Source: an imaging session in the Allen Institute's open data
# Inhibitory cells of visual cortex take turns while a mouse runs before a still picture

Halfway through this hour, a mouse gave up on its task. It all but stopped licking for water and started to run. The stripes in front of it went on rotating by a quarter turn every ten seconds or so, and between turns the picture stood still.

That lapse exposed a slow sequence among the inhibitory neurons of primary visual cortex. Each turn of the stripes drew a brief burst from most of them. A largely superficial group then swelled for a few seconds while a small opposing group sank. The opposing group recovered by about six seconds. If the picture stayed unchanged for about twelve, a third, deeper group switched on and usually stayed on until the next turn. In the longest waits the opposing group sank again and the superficial group returned. The full sequence appeared only during running. A picture that did nothing was therefore met by a succession of different inhibitory cells.

## The circuit and the experiment

Cortical inhibition comes from several families of interneurons. Parvalbumin cells inhibit the cell bodies of excitatory neurons. Somatostatin cells inhibit their dendrites, and also inhibit most other interneurons. VIP cells mainly inhibit somatostatin cells, and layer 1 cells act on the outermost dendrites. Which family is active helps determine which inputs an excitatory cell can hear.

In this five-month-old male mouse, all the inhibitory families carried the calcium indicator jGCaMP8s. Eight planes, from 38 to 310 µm deep, were imaged nearly eleven times a second, covering layer 1 to about the bottom of layer 2/3. The account rests on 413 cell bodies. It leaves out duplicates between planes and cells near the image border, where many faded artificially. The families cannot be told apart here, so the group names below describe activity only. Activity is fluorescence above baseline (ΔF/F, in percent), and differences are in percentage points.

The mouse was at an early stage of learning to report visual change. A stationary grating stayed on the screen and switched between vertical and horizontal 242 times, at intervals of 7 to 77 s. A lick within a second of a switch earned water, and a premature lick postponed the switch. Seventeen switches came with free water and count as neither hits nor misses. No pupil or eye measurements were available.

## The mouse stopped answering but kept seeing

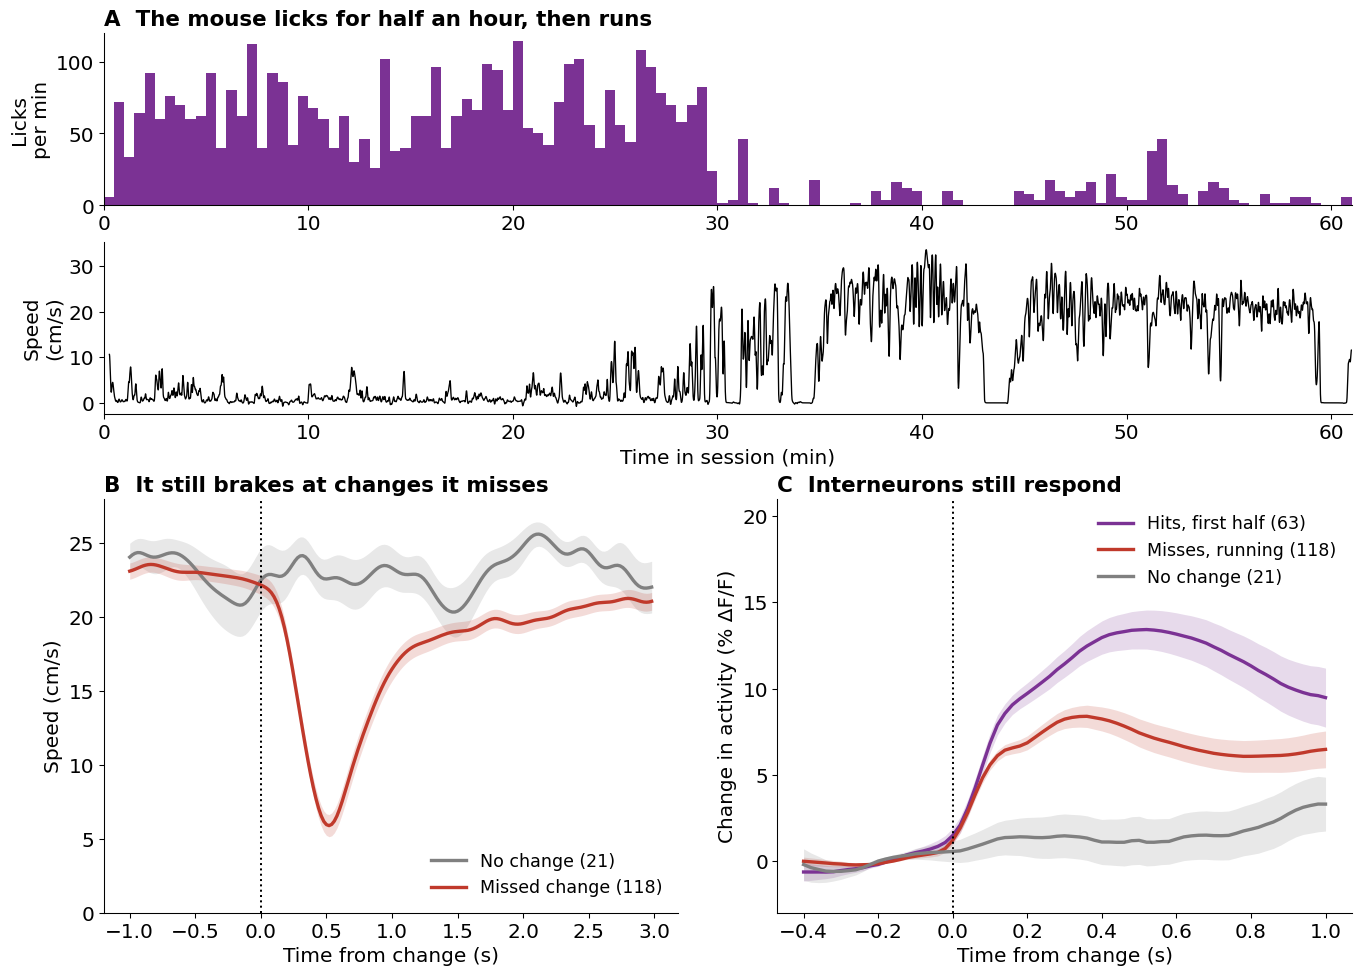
For 30 minutes the mouse mostly sat and licked (panel A), and it caught 63 of 68 changes. Much of this was guessing: it licked in bouts about every 3.4 s, and that rhythm alone would have caught about 55%. It also licked on 6 of 8 sham trials with no change. Then, having earned about 0.65 ml of water, it quit within a minute or so. It caught only 7 of the next 157 changes, and its mean speed rose from 2 to 17 cm/s.

Its legs still reported the changes. On 118 misses during running, speed fell on average from 23 to 6 cm/s within half a second (panel B; shading in all figures is standard error). The mouse at least halved its speed on 64% of these misses, but on only 1 of 21 sham trials.

The interneurons reported them too. Over the session, 78% were excited within half a second of a change and 5% were suppressed; a stricter allowance for stray light from surrounding fibres leaves 59% excited. The response reached half its peak within 0.1 s in the deeper planes and in about 0.2 s at the top of layer 1. Between 0.1 and 0.3 s it averaged 10 points on early hits and 7 on running misses (panel C), a gap that could reflect licking, running or elapsed time. The pattern that marked a change in the first half also identified 141 of the 150 later misses, with one false detection in 169 control moments. Twenty randomly chosen cells detected a change with 88% accuracy.

The failure thus lay beyond early vision, most likely in fading thirst. The braking could be an orienting reflex or the remnant of a learned stop to drink.

## Up to one cell in ten opposes the others during running

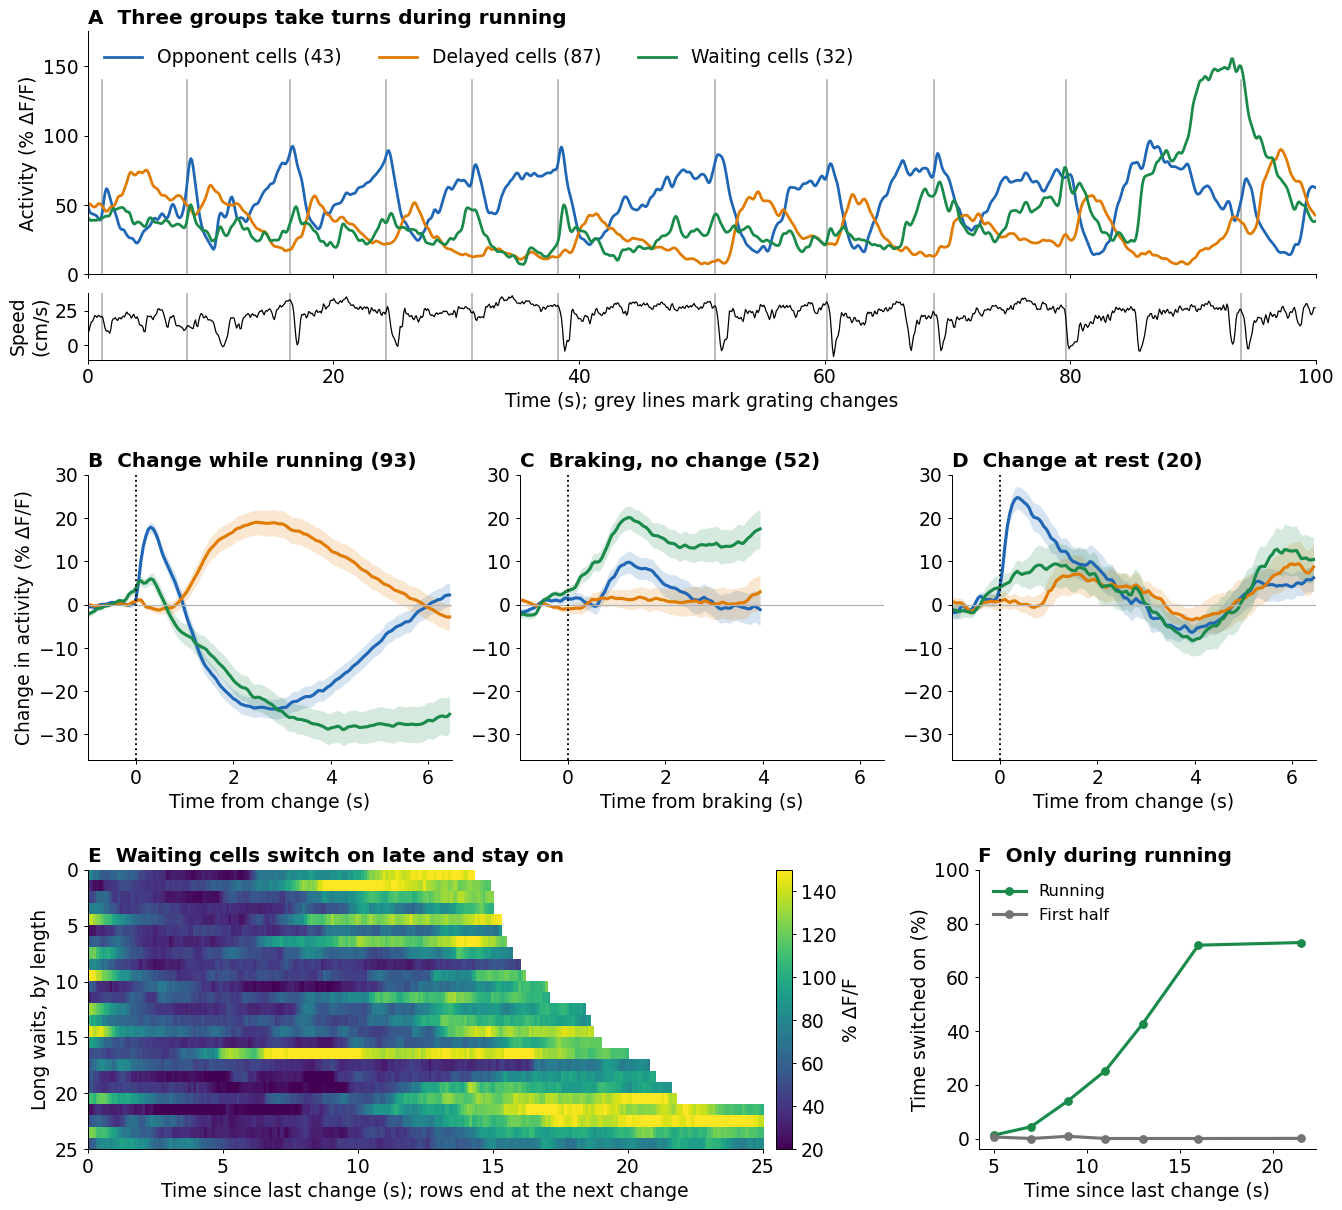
Most interneurons rose and fell together. During running, 43 cells leaned the other way, about 30 of them clearly, even six seconds or more after the last change (panel A). These "opponent cells" made up 5% of the two shallowest planes and 18% of the two deepest, although the deep ones often opposed only weakly. Their identity was stable: every cell that clearly opposed the population in the earlier part of the run still did so in the later part.

Their average activity correlated with that of all the other cells at −0.76 during running. The correlation was near zero while the mouse worked for water, when fast shared swings hid a weak, slower opposition, and +0.37 during rests. Some of the positive value at rest may be stray light from surrounding fibres. That light cannot explain the opposition, because the tissue around opponent cells brightened and dimmed in step with the tissue elsewhere. Nor did speed, licking or the grating on display account for it.

Running drove opponent cells hardest. They averaged 8% ΔF/F at rest, 24% while the mouse sat still but worked at the task, and 46% during running. A recently changed grating may matter as well. After the grating was removed at the end of the session, the mouse ran for a final ten seconds. Opponent cells then sat at 7%, against 44% at similar speeds with the grating, while the population as a whole doubled its activity. This is a single episode, and it followed a rest; earlier restarts brought smaller surges of the population too. Opponent cells also sank to 17% during running when a grating had stood for more than 20 s.

Other work shows that running boosts somatostatin cells mainly when a visual stimulus is present, especially a large one (Pakan et al., 2016, eLife; Dipoppa et al., 2018, Neuron). Somatostatin and VIP cells also prefer opposite contrasts and inhibit each other (Millman et al., 2020, eLife). The best guess is that opponent cells are somatostatin cells, which hold down their neighbours once running and a grating together drive them hard enough.

## A change tips the balance for five seconds

On 93 running trials with neither licks nor reward, opponent cells answered a change with a burst peaking at 0.3 s. They then fell from a starting level of 51% ΔF/F to 27% at 2.8 s, and recovered by about 6 s (panel B).

Most other cells moved the other way. Between 2 and 4 s after the change, 61% of all cells were reliably above their starting level, including 86% of those in the two shallowest planes. Among them were 87 "delayed cells" with no detectable initial burst, 61 of which lay within 116 µm of the surface. They reached half their peak at 1.3 s and peaked at 2.5 s, about 18 points up, even on trials not used to pick them. The further they rose on a given trial, the further the opponent cells fell (correlation −0.70). Delayed cells were also strongly driven in the final seconds without a grating, reaching 158%.

Braking explains only a small part of this exchange. When the mouse braked spontaneously, both groups were on average near their starting level 2 to 4 s later (panel C). Compared with steady running at the same time since the last change, braking lowered opponent cells by about 4 points and raised delayed cells by about 8. On 14 changes at which the mouse hardly slowed, opponent cells still fell by 14 points and delayed cells rose by 17.

The exchange did depend on state. At rest, opponent cells gave their full burst, but they had little ongoing activity to lose, and delayed cells rose only weakly and briefly (panel D). On rewarded trials in the first half, delayed cells were 12 points up after 2 to 4 s, but opponent cells had not fallen below their starting level.

Delayed cells are plausibly VIP and layer 1 cells. In the familiar account, a surprise excites VIP cells that then silence somatostatin cells. The timing here cannot show which group leads. Opponent cells dropped below their starting level at about 1 s, just as delayed cells began to rise, and both were halfway at 1.3 s. The delayed cells may suppress the opponent cells or be released by them, or both groups may follow a slow arousal signal.

## A deeper group switches on when nothing happens

Another 32 cells were also turned down by a change during running, but they were not opponents and they recovered much later. None lay above 154 µm, and 29 lay at 192 µm or deeper.

These "waiting cells" came into their own in the 25 running intervals that lasted at least 14 s. Their activity climbed from 43% ΔF/F around 5 s after the change to 93% around 13 s, while speed held at 22 to 23 cm/s. The climb occurred in all 11 such intervals without a lick. A group chosen from short intervals alone climbed in 24 of the 25 long ones.

The onset varied from one interval to the next (panel E). Counting 90% ΔF/F as "on", the group switched on in 22 of the 25 intervals, after a median of 12 s and a range of 5 to 21 s. It then usually stayed high until the picture changed. All 34 changes that found it on turned it down, on average from 115% to 49% within four seconds. Without a change it held its level over the same span, and spontaneous braking did not lower it.

As waiting cells came on, the other two groups traded places again. In the nine running waits that reached 20 s, opponent cells fell every time, on average from 68% around 9 s to 28% around 19 s. Delayed cells rose in eight of the nine, from 24% to 62%. They therefore mirror the opponent cells even without a change to set them off.

In later stages of this task, VIP cells ramp up when an expected image is omitted (Garrett et al., 2020, eLife). Waiting cells could likewise signal that a change is overdue, since the median interval in this half was 9 s. Two observations weigh against expectation. The cells showed no climb in 42 long waits during the first half, when a change mattered most to the mouse (panel F), although its own licks then kept restarting the wait. They were also on after the grating was removed. A simpler guess is that running excites them, a fresh image suppresses them, and they escape as the response to that image adapts.

## Interneurons seem to track where the stripes lie

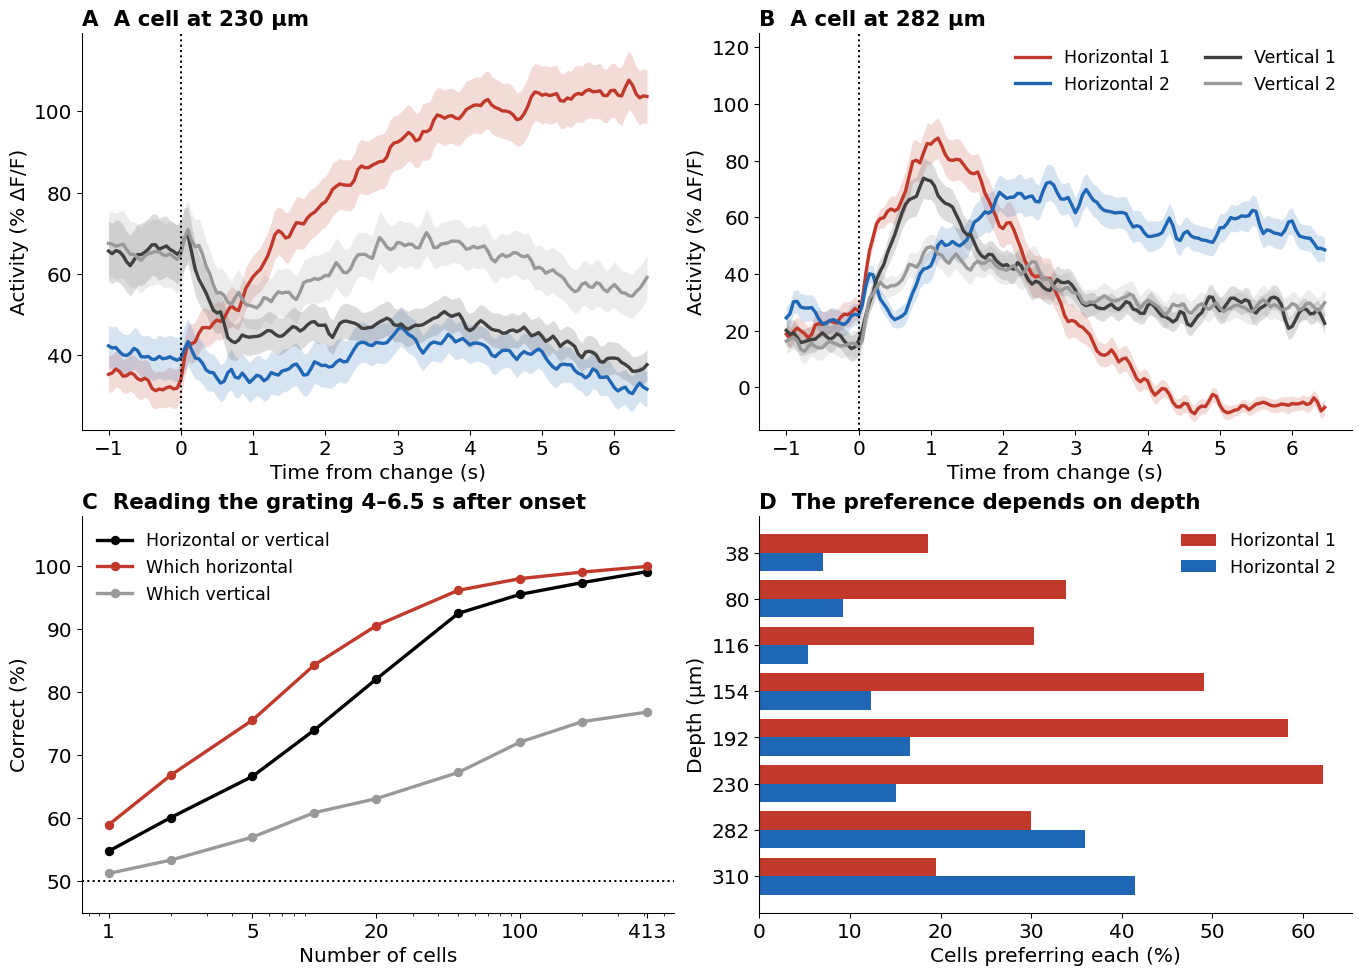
Each orientation came in two versions, half a turn apart. For a stationary grating, that rotation keeps the orientation and should alter only where the light and dark bars fall, though the images themselves were not available to confirm this. Interneurons pool many neighbours, and might be expected to ignore such a detail.

They did not. Between 4 and 6.5 s after onset, 55% of cells distinguished the two horizontal gratings, about as many as distinguished horizontal from vertical (50%). Twenty random cells told the two horizontals apart on 91% of held-out trials, and read orientation on 82%. The whole population scored 100% and 99% (panel C). The distinction grew while the picture stood still, roughly doubling between half a second and six seconds. After 20 s it could still be read on 16 of 18 trials. Panels A and B show two of the clearest cells.

Preference varied with depth. From 116 to 230 µm, 106 cells preferred the first horizontal grating and 26 the second. In the two deepest planes the split was 23 to 35 (panel D). The imaged patch views a small part of the screen, so its cells probably share the same few bars. Their bias may reflect sustained input about local brightness or the position of an edge.

The two vertical gratings were much harder to separate, with only 9% of cells distinguishing them. Within either half of the session the population identified them about 85% of the time, but the code from one half failed in the other (37% and 54% correct). The horizontal code carried over almost perfectly (97% and 100%). Head-fixed mice move their eyes mainly sideways (Meyer et al., 2020, Current Biology). A sideways shift of gaze between drinking and running would displace vertical bars on the retina and leave horizontal ones in place. That fits, but cannot be checked here.

Horizontal gratings also left a trace. Between 4 and 6.5 s after one had been replaced, the population still revealed which it had been on 89% of trials. Only about one cell in twenty carried this trace on its own, and four in five of those had reversed their preference. Lingering calcium would preserve the preference, so these cells may carry a negative afterimage, produced by adaptation in the retina or later. Across the whole population, however, the trace was only faintly a negative of the original pattern (correlation −0.15).

## Running acts most strongly at middle depths

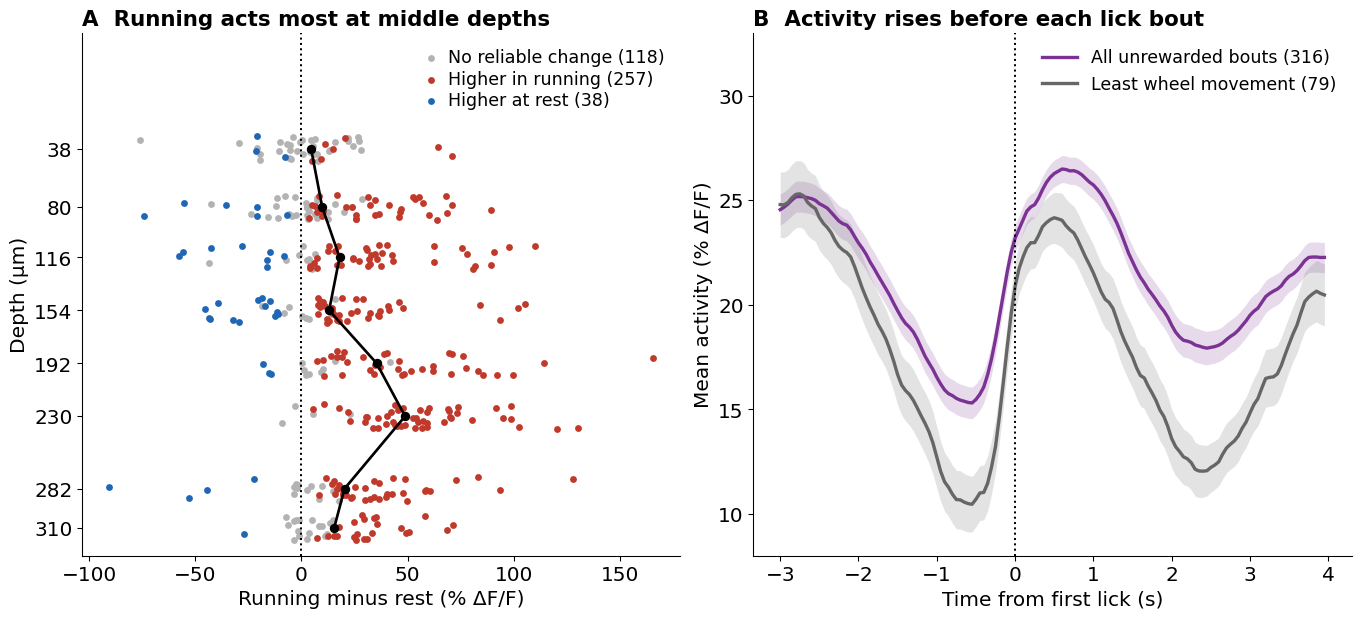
Four rests, totalling under four minutes, interrupted the second half. Compared with every one of them, running raised activity in 62% of cells and lowered it in 9%. At 230 µm, 49 of 53 cells were raised, and the median cell gained 49 points. At 38 µm only 7 of 43 were reliably raised, and the median gain was under 5 points (panel A, black line). Five random cells distinguished running from rest with 91% accuracy, and twenty with 99%.

Of the 38 cells that preferred rest, 30 lay at 154 µm or shallower. Most dimmed during running while the tissue around them brightened, which argues against a shared optical artefact. Molecularly identified interneurons include such rest-preferring subtypes, among them some neurogliaform and superficial VIP cells (Bugeon et al., 2022, Nature).

The cells seemed to follow state more than speed. Once the mouse was running, going faster added nothing (median correlation with speed −0.12). Cells raised by running averaged 4% ΔF/F at rest, 19% when the mouse sat still but worked at the task, and 46% during running. A graded arousal input, such as acetylcholine, is a likely contributor.

## A wave of activity precedes guessing licks

In the first half, the population pulsed with the mouse's guesses. Around 316 unrewarded lick bouts, all far from any change, 85% of cells increased their activity. The rise began about 0.6 s before the tongue touched the spout, was 70% complete at contact, and peaked 0.6 s afterwards (panel B). Its height, 11 points from trough to peak, rivalled the response to rotating the entire grating. Opponent cells joined in with the rest.

The wave was no smaller in the quarter of bouts with the least wheel movement. It is unlikely to be a tongue command, though. Small movements of the wheel began at about the same time, and swings of similar size occurred during rests with no licking at all. Running roughly halved these fast swings. The wave probably reflects a brief arousal or a preparation of the whole body, which in a thirsty mouse ends in a lick.

## What this suggests about the circuit

In this one mouse, the same interneurons worked in two ways. While the animal sat and guessed, they mostly surged together with its actions. While it ran, they divided into opposing groups whose balance depended on how long ago the scene had changed. Running, satiety and time in the session all changed together, and only the short rests help to separate them. Unmeasured movements of the eye or pupil could also contribute to the slow sequence.

If opponent cells are indeed somatostatin cells, each visual change during running would relieve excitatory dendrites of some of their inhibition for about five seconds, while other interneurons took over. Testing that requires the cells' molecular identities and a recording of their excitatory targets. What the session shows directly is that the activity of inhibitory cells keeps shifting for more than ten seconds after a single change of picture, even in an animal that has stopped reporting it.

